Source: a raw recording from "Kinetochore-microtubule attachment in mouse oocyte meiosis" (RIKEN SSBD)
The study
The authors ask how the stability of kinetochore-microtubule attachments is regulated in space and time during meiosis I in mouse oocytes, including the roles of Aurora B/C kinases, bivalent stretching and kinetochore phosphorylation.

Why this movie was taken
It is one of many live recordings, filed with a set using AZD1152, an Aurora B/C inhibitor, reportedly added 3 h after nuclear envelope breakdown. The frame of addition is not recorded, and the set may include untreated controls, so treatment of this oocyte is not certain. It is one of two recordings in the session, probably consecutive parts; which part is unsure. Left: confocal fluorescence, mEGFP-CENP-C (green, kinetochores) and H2B-mCherry (magenta, chromosomes), a maximum projection of 17 planes 1.5 µm apart, so depth is lost and separate objects may overlap. Right: transmitted light, middle plane only. 150 frames, about 5.14 min apart, 0 to 766.4 min from the start of the file; the meiotic stage at the first frame is not recorded. Field 30 µm, 0.119 µm per pixel. Microtubules are not labelled. Whole-field jumps are probably microscope re-centring. Images are smoothed, contrast is fixed, bleaching is uncorrected.

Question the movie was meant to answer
How do kinetochores and chromosomes behave over time in an oocyte from the Aurora B/C inhibitor set?

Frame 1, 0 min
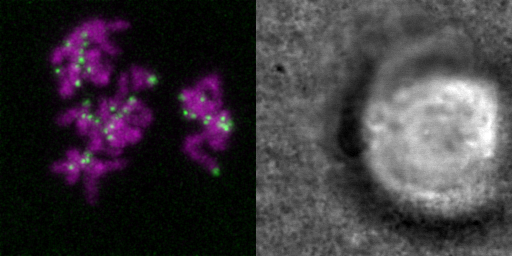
The system is the chromosome-segregation machinery of a mouse oocyte in meiosis I. Twenty bivalents, each a pair of homologs linked by chiasmata, must align on an acentrosomal spindle so that their homologs can separate into egg and polar body. Each homolog's two sister kinetochores normally act together, giving about 40 functional units. In other work, Aurora B/C destabilises wrong attachments by phosphorylating kinetochore proteins, and stretching of correctly attached bivalents helps stabilise them. The recording asks what chromosomes do when that activity may be inhibited, though treatment of this oocyte is unconfirmed.

The chromosomes are condensed but unaligned: H2B marks several irregular clusters spread across about 20 µm, one well apart from the rest, with no plate. CENP-C already marks compact kinetochores, some at the tips of chromosome arms, as expected for telocentric mouse chromosomes; they point in varied directions and do not form two opposed rows. This fits early prometaphase, before bivalents share a spindle axis, but severe misalignment later in meiosis I remains possible. In transmitted light a sharply refractile round body, with a bright core about 15 µm wide, lies above or below part of the chromatin. It is most probably an oil droplet left by injection, since other oocytes of this set carry one too; it is unlikely to be nuclear territory or a polar body. One frame cannot reveal attachments.

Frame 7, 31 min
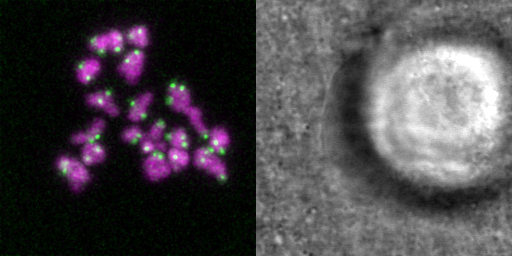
The oocyte is resolving its chromosomes into separate, compact bivalents, which strengthens the reading of early prometaphase over late misalignment. The shared H2B masses break up mainly between about 10 and 21 min. By 31 min most chromatin lies in discrete, rounded bodies only a few micrometres long, several with well-separated CENP-C spots, though overlap prevents a count of 20. Condensin- and topoisomerase II-driven arm shortening and disentangling probably underlie this; the brighter H2B fits denser packing, although continuing reporter expression could add to it. A few arms lag, including one still drawn out as a thin strand toward the formerly isolated group.

Kinetochores still point in mixed directions and no plate or common axis exists, so individualisation is preceding alignment. Whether Aurora inhibition already acts cannot be told from this stage. Two sibling oocytes in recordings with the same part number begin with bivalents already in a belt or stretched along an axis, hours further on; if all share a dish and the drug was added by the clock, this oocyte entered M phase late and may have met the inhibitor early. The droplet persists beside only some chromosomes, and a faint curved margin outside it bounds those lying alongside, perhaps the edge of the former nuclear territory.

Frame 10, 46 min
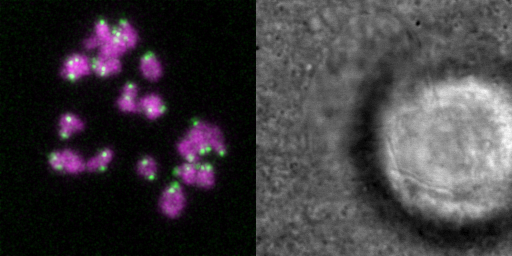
The oocyte is rearranging its bivalents in space. They have not aligned: the middle of the array thins out as chromosomes gather into upper, left and lower-right groups, with a few between, and the whole spread lengthens by a few micrometres. In other mouse oocytes, microtubules first form a round, apolar spindle and chromosomes move along its surface into a prometaphase belt [PMC12457643]. An early step of this is possible here, but kinetochores do not face a common centre as they do in belts of sibling oocytes, which have arms outward and CENP-C inward. Microtubules are unlabelled and the projection hides depth.

The drawn-out strand separates from the upper bivalent by 36 min, with CENP-C at its free tip. By 46 min it shortens into the lower-right group, where overlap blurs individual outlines. It was therefore probably a stretched bivalent, which either recoiled or finished compacting. Kinetochore pairs still point in mixed directions, so biorientation is not evident.

The refractile body stays sharply round while chromosomes rearrange independently, as expected of an oil droplet rather than nuclear material.

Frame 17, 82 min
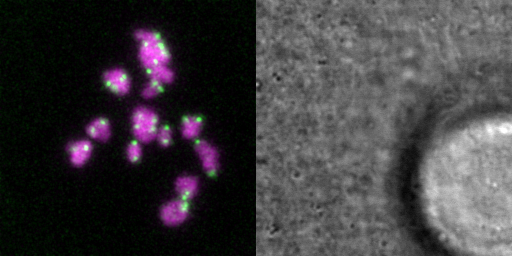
The oocyte still has no plate, and part of its chromosome set abruptly breaks away. Until 72 min the bivalents mostly shuffle slowly, with two central bodies coming together in projection. Then two or more bivalents from the lower-right group shift 8 to 9 µm toward the edge of the field in about 5 min, and by 82 min they are out of view. Neighbours move much less, so re-centring cannot explain this. Fast transport along microtubules, by kinetochore dynein or by motors on the arms, is plausible, as is cytoplasmic flow around the droplet. The lower chromosome content reflects this exit from the imaged volume, not loss from the oocyte.

From about 62 min, a right-hand bivalent lies drawn out to roughly 4 µm with CENP-C at both ends, the shape expected if opposing forces pull its homologs. Others keep both kinetochore signals on one side, so any biorientation is local and lacks a common axis. Aurora inhibition remains an uncertain explanation.

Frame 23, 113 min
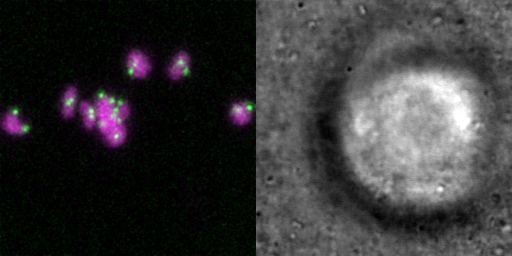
The chromosome set disperses instead of congressing, and no single spindle axis gathers it. Spreading is slow until about 93 min. Two bivalents flanking the array then separate from roughly 13 to 26 µm by 113 min, about 0.7 µm/min, as upper, lower and far-left groups leave the field. Unequal directions and rising separations rule out re-centring alone, while several central bivalents crowd together.

Two bivalents travelling left keep CENP-C on the side facing the array, so their arms lead. That argues against kinetochore-led dynein pulling for these two and fits pushing on arms or bulk displacement. The presumed droplet moves beneath or above the central cluster meanwhile, with scattered chromosomes around it, so it may be displacing them or distorting a weak spindle; hidden depth leaves this open. The stretched bivalent keeps CENP-C at both ends until it exits.

This scatter makes my earlier suggestion of normal prometaphase-belt formation less likely. It cannot be assigned to Aurora inhibition.

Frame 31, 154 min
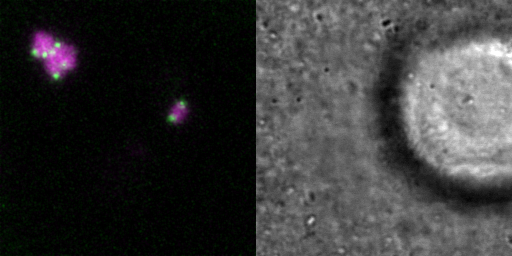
The oocyte still builds no shared plate, but part of its chromosome set now behaves as a coherent subgroup. Between 129 and 139 min the central bivalents form a compact bar that bends into an arc, with most CENP-C signals along one face and arms toward the other. Kinetochores facing a local microtubule focus would produce this one-sided, almost monopolar arrangement; passive packing is an alternative.

By 149 min two multi-bivalent groups are in view. The lower one is probably that arc, reoriented; the other may have re-entered from outside. The lower group is gone by 154 min, although the shared shift of the remaining chromosomes and presumed droplet should have kept it in frame, so it probably moved separately, perhaps out of imaged depth. The falling chromosome count again reflects limited sampling.

The remaining lone bivalent has CENP-C at opposite ends, only about 2 µm apart. That geometry permits biorientation but gives little sign of strong stretching. AZD1152 timing remains unknown.

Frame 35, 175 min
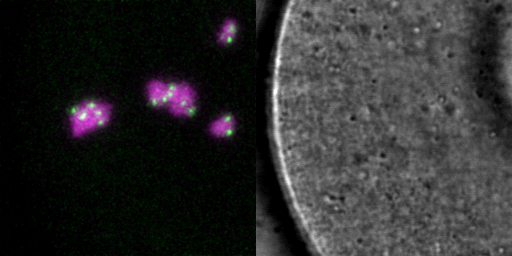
The oocyte is now bringing some scattered bivalents back toward one another, but still without a plate. Between 159 and 175 min the gap from the upper multi-bivalent group to the returning left-hand group falls from about 16 to 10 µm, and to a lone lower bivalent from about 15 to 7 µm. Opposing vertical movements show real convergence beyond re-centring. Shared microtubules or flow could draw them in; movement in depth could contribute. Gathering is incomplete: another two bivalents separate from roughly 2 to 6.5 µm by 170 min, before one exits.

The left-hand group keeps most CENP-C on the side facing the other chromosomes, with arms toward the cortex, extending the one-sided pattern seen earlier. The lone lower bivalent also keeps both signals on one side, so biorientation is not evident.

The oocyte edge enters view by 170 min, placing the left-hand group about 8 µm from the cortex in projection. This may reflect re-centring or oocyte movement, and does not establish spindle migration.

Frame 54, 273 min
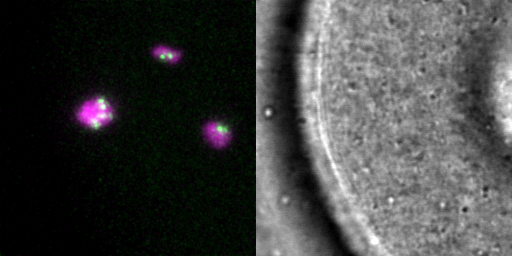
The oocyte's attempt to gather its chromosomes fails, so the convergence I described at 175 min was transient. The left-hand and upper multi-bivalent groups draw slightly closer by 190 min, but are about 15 µm apart by 206 min, moving in opposite vertical directions. The departing group has one CENP-C signal on a tapered tip, suggesting local pulling, and leaves the imaged volume by 226 min.

The left-hand cluster stays together throughout. From 206 min its CENP-C lies mostly along the face toward the cell interior, with arms toward the cortex. A persistent monopolar-like attachment would explain this, though cohering arms could also hold the cluster together. From 242 to 273 min it nears the cortex by roughly 4 µm, while the cortex, presumed droplet and lowest lone bivalent shift together. Actin-driven movement is possible, but the changing focal plane weakens this measurement.

One lone bivalent carries CENP-C at opposite ends at 242 and 257 min; two others keep theirs close together, so no common division axis is evident.

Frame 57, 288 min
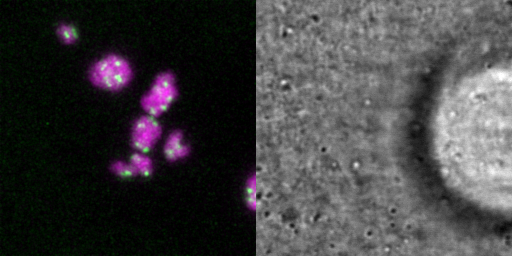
The oocyte still holds much of its chromosome set as scattered groups, which supports reading the earlier low counts as limited sampling. By 288 min at least five multi-bivalent or irregular groups are in view, several in a loose chain beside the presumed droplet. Their sudden return, with the cortex leaving view and the droplet entering, fits a shifted field and perhaps depth, so it is not evidence of renewed gathering on its own.

If the large left-hand cluster at 288 min is the one followed earlier, it approached the right-hand groups from about 17 to 6 µm in roughly 5 min; its opposite displacement would exclude pure re-centring, but a different cluster may have entered. The cortical approach I described to 273 min is not sustained and may have been focal change.

CENP-C now spreads across this cluster rather than lining one face. Rotation toward the viewer could explain that, but it weakens the persistent monopolar reading. A neighbouring group carries CENP-C at both ends, yet no axis is shared.

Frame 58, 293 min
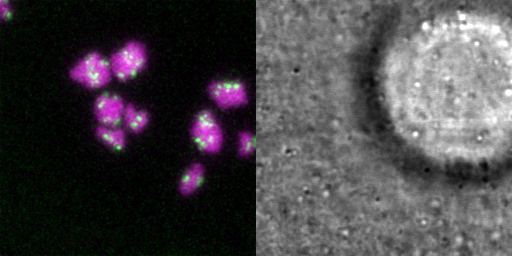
The oocyte is drawing one subset of bivalents closer together, although its chromosomes still form separate groups with no plate. The large cluster moves about 1.7 µm nearer its upper neighbour and about 3 µm nearer the central group. The lower groups also close in, while the upper and central groups separate by about 1 µm. These unequal movements survive the shared field shift, so some regrouping is real in projection. Local microtubules, adhesion between chromosome surfaces or flow around the presumed droplet could drive it.

The field shift mainly uncovers several more groups near or overlapping the droplet, again showing that chromosomes persist outside view. One newly visible group lines CENP-C along a single face with its arms opposite, so one-sided organisation remains locally plausible. The neighbouring group carries CENP-C on several sides. A lone bivalent has signals about 1.8 µm apart across its short axis, which permits biorientation but gives no sign of stretching. None of this identifies Aurora inhibition.

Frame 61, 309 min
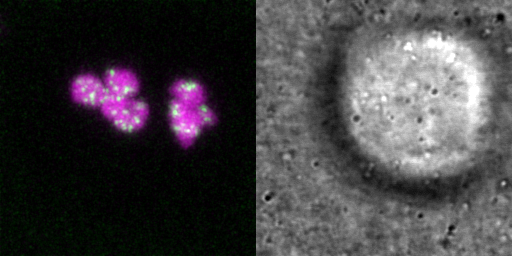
The oocyte now gathers its scattered chromosomes into two compact assemblies, extending the regrouping seen at 293 min across nearly the whole visible set, but forms no plate. The three central groups pack into one mass within about 5 min; by 309 min the left and upper clusters touch it. On the opposite side, the lowest bivalent and two neighbouring groups join the elongated group more gradually. The separation between assemblies falls from about 12 to 7 µm in projection, mostly before 298 min, so this is real convergence rather than re-centring.

A shared microtubule array could pull them together, with adhesion between arms then holding them; flow or movement in depth could contribute. The upper right-hand group keeps CENP-C on its outer face, so its arms lead, which argues against kinetochore-led pulling there. Elsewhere CENP-C is scattered over the masses, with no common bioriented axis. The left-hand assembly now partly overlaps the presumed droplet, probably above or below it.

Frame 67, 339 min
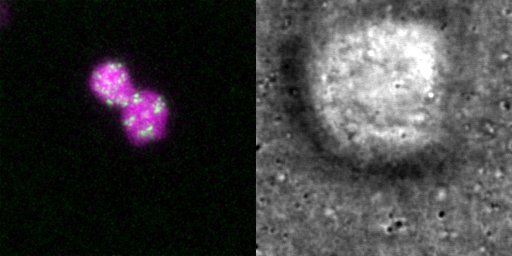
The oocyte fuses most of its visible chromosomes into one two-lobed assembly but loses another cluster, so the gathering I described at 309 min was incomplete. By 314 min the right-hand group has rounded up, taking in its side bivalent. The central mass tapers toward it and makes contact by about 319 min in projection, with CENP-C at the leading tip. Kinetochore-led pulling is therefore plausible at this contact, unlike the arm-first approach noted earlier.

One round cluster instead splits off the far end of the chain, moving from about 4 to 12 µm away by 334 min, fastest between 319 and 329 min. It then reaches the field edge, helped by a field shift. Meanwhile the small sphere and its neighbour merge into a bar, then a rounder lobe by 339 min, though the bar turning in depth could contribute.

Rounding without alignment suggests clumping by sticky arms or a small microtubule focus rather than biorientation. CENP-C dots remain scattered over both lobes, without opposed rows.

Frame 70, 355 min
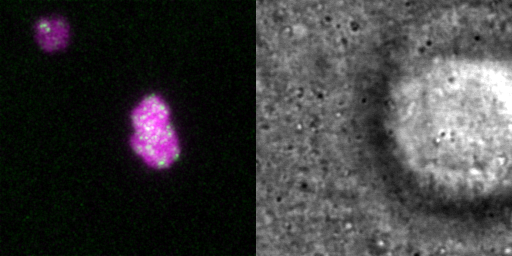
The oocyte is consolidating most of its visible chromosomes into one mass rather than aligning them. The two lobes move from about 6 to 3 µm apart, centre to centre. The waist persists at 350 min but nearly disappears by 355 min, leaving an ovoid about 9 by 5 µm. It also turns through roughly 30°, mostly before 350 min, so tilting in depth could exaggerate the shortening. CENP-C dots cover the ovoid without two opposed rows, so its elongated shape is not evidence of a metaphase plate. Adhesion between arms, or pulling by a shared microtubule focus, could produce this coalescence.

The mass also shifts several micrometres toward the presumed droplet's edge. A round cluster, probably the one that split off earlier, re-enters view still about 16 µm away. From 350 to 355 min it moves with the droplet, so its return mainly reflects a field shift. Its brightest CENP-C faces away from the mass, which gives no sign of kinetochore-led return. Aurora inhibition remains possible but untested here.

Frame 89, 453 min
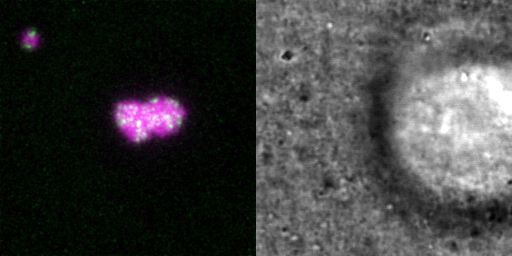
The oocyte completes the consolidation seen at 355 min, then reshapes the mass without forming a plate. By 370 to 401 min the lobes have merged into a compact body about 7 by 6 µm. It broadens to nearly 9 µm by 422 min, with its long axis now almost perpendicular to that at 355 min. Between 437 and 453 min a waist returns, with lobes about 4 µm apart.

This is not evidence of anaphase: chromatin stays continuous across the waist, and CENP-C dots remain scattered over both lobes. Turning of a lopsided, loosely joined clump would explain the reversal. Local microtubule forces could also deform it, while cohering arms hold it together.

The round cluster dims and leaves the imaged volume by 386 min. A separate body about 2 µm wide, probably one bivalent, appears by 370 min and stays roughly 14 to 17 µm from the mass, without sustained approach. Its CENP-C arrangement changes repeatedly; spots at opposite ends at 453 min permit biorientation but show no strong stretching. Whatever gathered the main mass does not recover this bivalent.

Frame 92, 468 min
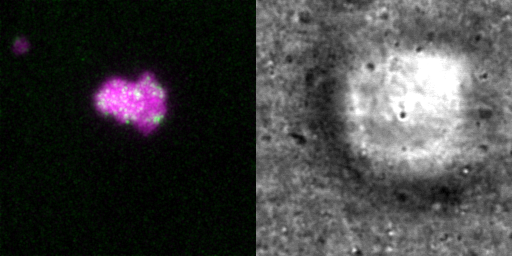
The oocyte reshapes one lobe of its chromosome mass without separating it from the other. The lobe nearer the presumed droplet's centre extends across the long axis, from about 5 µm at 458 min to 7 to 8 µm at 468 min, while the lobes stay about 4 µm apart and joined by chromatin. This weighs further against anaphase.

One end of the lengthening lobe is a CENP-C-poor chromatin point beside a bright CENP-C cluster, so chromosome arms probably protrude there. Microtubules pushing arms or loosening of the clump could do this, but a flattened lobe turning into view would look similar. CENP-C stays scattered over the other lobe, without bioriented rows.

The lone bivalent vanishes at 458 and 463 min, then returns dimmer, still about 15 µm from the mass. The shared shift should have kept it in the field at 458 min, so movement in depth is likelier than loss. The mass now overlaps the droplet more, probably above or below it.

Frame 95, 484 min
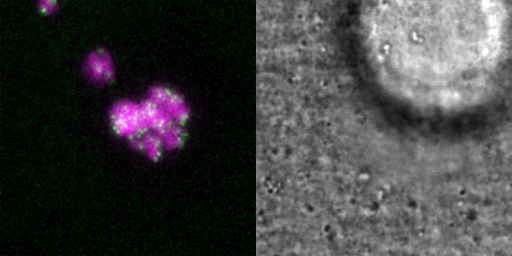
The oocyte is loosening its chromosome mass rather than progressing toward a plate, probably because a spindle is beginning to assemble beside it. From 478 min, and more clearly at 484 min, the cytoplasm next to the mass becomes smoother and poorer in granules than elsewhere, like the zone that the spindle occupies in a sibling metaphase oocyte; no such clearing surrounded the mass from 360 to 468 min. Microtubules are unlabelled, so this is inference.

Between 478 and 484 min, the mass widens across its shorter axis from about 7 to 8-9 µm and separates into several lobes. The newly exposed interior-facing lobes, away from the presumed droplet and toward the smooth zone, carry CENP-C at their outer tips. Outward pulling on kinetochores is plausible there, contrasting with the arm-led protrusion at 468 min, though a reoriented clump or chromosomes arriving from depth could look similar.

A round cluster about 3.6 µm wide appears touching the mass at 478 min, then moves from about 6 to 9 µm away, centre to centre. The mass has not shrunk, so the cluster more probably emerged from depth than split off. It may be the one lost by 386 min.

The lone bivalent also ends farther from the mass, about 18 µm. The mass moves opposite to both bodies and the droplet, excluding pure re-centring. No opposed kinetochore rows indicate anaphase.

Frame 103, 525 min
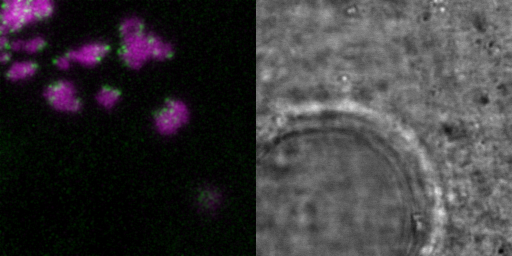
The oocyte breaks up its chromosome clump around what is probably a newly formed spindle region, which rules out lasting consolidation. By 489 min the interior-facing lobes become several small separate bodies, the farthest about 9 µm from the clump's centre, against roughly 4 µm for the leading tip 5 min before; some carry CENP-C on outward sides, so kinetochore-led pulling is plausible for these. The round cluster meanwhile returns to within about 6 µm, so its earlier departure was brief. From 494 to 509 min the groups spread around a smooth, granule-poor patch of cytoplasm, and at 504 min most CENP-C faces that shared interior. Chromosomes on the surface of a round spindle, arms outward, would look like this; in other oocytes such an apolar spindle precedes the prometaphase belt [PMC12457643]. The orientation is less consistent at 509 to 514 min, and microtubules are not labelled.

Scattering continues: by 525 min at least eight groups span over 20 µm. A 13 µm chromosome bar at 509 min resembles a plate in outline, but lacks opposed CENP-C rows and leaves view by 520 min. Anaphase looks unlikely because no two chromosome sets separate along one axis, although individual homolog separation cannot be excluded.

Chromosomes now lie on another side of the presumed droplet, whose altered contrast indicates focal change. Weak cohesion between bivalents or droplet movement could add to the dispersal; field and depth shifts exaggerate it.

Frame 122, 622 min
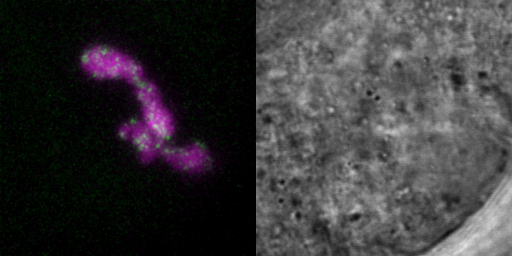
The oocyte holds its chromosomes around a spindle-like region, arms out and kinetochores in, and then appears to attempt division without separating them. By 540 to 556 min several groups pack around a lobed mass; at 566 to 576 min separate groups and a bar about 13 µm long lie apart again. From 550 to 607 min most groups carry CENP-C on the side facing the middle of the array, and the cytoplasm around them stays smoother than farther away until about 576 min. That is the polarity seen in the belts of sibling oocytes and supports attachment to a shared microtubule array, though not biorientation, since no opposed CENP-C rows form.

From 592 to 607 min chromosomes are drawn into thinner strands, including one row about 10 µm long with several CENP-C dots. At the same time a notch cuts into the nearby cortex, and by 607 to 622 min it bounds a rounded lobe roughly 20 µm across, with some chromosome groups extending over or into it. This is probably an attempted polar body, so anaphase-promoting activity may have begun. No clean anaphase follows: in a sibling oocyte imaged as often, two sets part by about 12 µm within one interval, whereas here the groups join by 622 min into one bent chain about 20 µm long. Sticky arms could hold it together. Individual homolog or sister separation cannot be excluded, and field shifts may bring different chromosomes into view.

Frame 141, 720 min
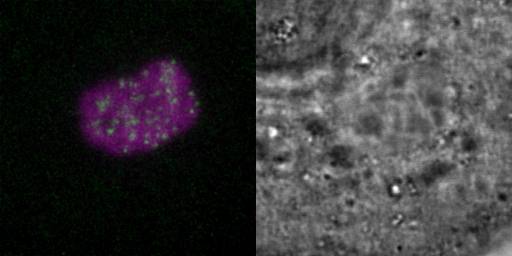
The oocyte abandons its attempted division and packages its chromosomes into what is probably one nucleus. At 628 to 633 min the rounded cortical lobe is still cut off at its base, with the chromosome chain lying across that base. At 638 min the visible lobe lies clear of the chain, and from 643 min it is no longer seen; by 653 min the cortex in view has no notch. The lobe was probably withdrawn, although a focal change could hide it. Retraction of a partly extruded polar body is what other work describes when Aurora B/C function is blocked, by a dominant-negative kinase or by inhibitors including AZD1152 [PMC3937256]. It fits inhibition here without proving it.

By 638 min the chain has thickened into a smooth crescent; it then shortens and fills in, so individual bivalents can no longer be distinguished. From 669 to 720 min its width grows from about 8 to 10 µm while its length stays near 15 µm, and H2B becomes dimmer and more even. Summed H2B signal barely changes, so spreading rather than bleaching explains most of the dimming. Decondensation after Cdk1 activity falls, with envelope reformation and nuclear import, would explain the swelling. Oocytes normally pass from meiosis I to II without an interphase [PMC4418673], so this is abnormal. CENP-C dots spread apart but persist, as expected of a protein that stays at centromeres in interphase.

One chromosome body about 2.5 µm wide stays outside. It is in view from 638 to 648 min, about 15 µm from the crescent and brighter in H2B, so it had not joined the decondensing mass; it then leaves view.

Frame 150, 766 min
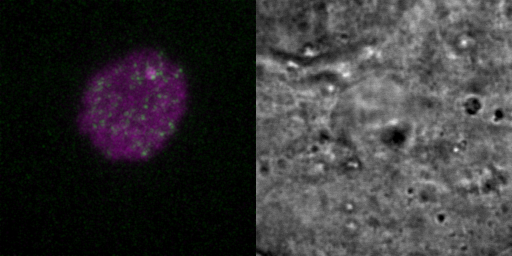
The oocyte completes what is probably a single interphase-like nucleus, strengthening the M-phase exit I proposed at 720 min. The indented chromatin body rounds up mainly between 730 and 751 min, as its notch fills, then changes little; it ends about 14 by 12 µm. Continued nuclear import and chromatin decondensation under a re-formed envelope would inflate it this way. A smooth arc in transmitted light follows part of the H2B edge at 766 min, as expected of that unlabelled envelope. CENP-C foci become finer, dimmer and more evenly spread, consistent with centromeres dispersing as chromosomes unfold, though bleaching may contribute.

Not all chromatin need be inside. A small H2B and CENP-C body lies just beside the nucleus at 746 min, and at 766 min a compact, brighter H2B spot overlaps it in projection. These could be the chromosome body left out at 638 to 648 min, still condensed, although depth is lost and identity is uncertain.

The curved boundary beside the nucleus is most probably the defocused droplet, which has kept that position since about 643 min, rather than a polar body. No separate compartment containing chromosomes is seen.

Overall, the oocyte never formed a stable plate or showed bulk homolog segregation here; a cortical lobe formed and was probably withdrawn before it built this nucleus. Failed alignment with failed cytokinesis fits Aurora B/C inhibition. The droplet alone is a weak explanation, because a sibling oocyte with one of similar size aligned its bivalents and extruded a polar body. Unconfirmed treatment and incomplete sampling still prevent firm attribution.

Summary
In meiosis I, a mouse oocyte normally aligns its bivalents on a spindle so that homologs can separate into egg and polar body. Here CENP-C-marked chromosomes began condensed but unaligned, and the oocyte resolved them into compact bivalents by 31 min. Instead of congressing, they scattered from about 46 to 113 min, some moving several micrometres within one frame interval. Two assemblies formed by 309 min and merged into one rounded mass by 355 to 401 min. From 478 min a granule-poor, spindle-like zone appeared beside the mass, which broke into at least eight groups by 525 min. From 550 to 607 min most groups turned their kinetochores inward and arms outward, as in a prometaphase belt, but never formed a plate. A cortical lobe, probably an attempted polar body, was cut out from about 592 to 633 min while chromosomes joined into one chain; it was then no longer visible and probably withdrew. From 669 to 766 min the chromatin swelled and rounded into one probable nucleus, with at least one chromosome body apparently left outside. Microtubules were unlabelled, and many disappearances reflect chromosomes leaving the imaged volume.

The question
The movie answers it partly. It shows what chromosomes did: they failed to hold a stable plate, CENP-C never formed two opposed rows, and no bulk homolog segregation was seen, although the same sampling catches anaphase clearly in a sibling oocyte. Frames at 113, 309, 468 and 525 min show dispersal and plate-less clumping; 550 to 607 min show kinetochores facing a shared centre; 607 to 638 min show the lobe and its recession; 669 to 766 min show probable exit into one nucleus. A few bivalents had CENP-C at opposite ends (82, 154, 453 min), permitting local biorientation, but stretching was convincing only around 62 to 113 min. Misalignment with polar-body retraction is reported when Aurora B/C is blocked [PMC3937256], so the behaviour fits inhibition. Treatment and its timing are unconfirmed, attachments cannot be seen and sampling is incomplete.

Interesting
1. The spindle-like zone appeared only about 8 h into the file, after the chromosomes had clumped; before that, kinetochores shared no orientation. Spindle assembly may have been delayed or weak. The clearing is measurable; that it is a spindle is a guess. The oil droplet is an unlikely sole cause, since a sibling with one of similar size aligned and divided. Label tubulin, and compare treated and untreated oocytes.

2. Bivalents repeatedly packed into rounded clumps with scattered CENP-C (309, 355 to 401 min), then came apart; another oocyte of this set also gathered its bivalents into a ball and loosened it. This may mean reversible surface adhesion, or collapse onto transient microtubule foci. The clumping and loosening are fairly certain; the cause is not. Depolymerise microtubules acutely, or perturb Ki-67, a chromosome-surface protein, and see whether clumps persist.

3. The oocyte seems to have tried cytokinesis without segregating its chromosomes, withdrawn the lobe and built a nucleus, leaving unreduced DNA in the egg. I am confident of the lobe, fairly confident of the nucleus, and less sure of the retraction because focus changed. Label membrane and lamin, image the whole oocyte, and count centromeres and chromosomes in three dimensions.

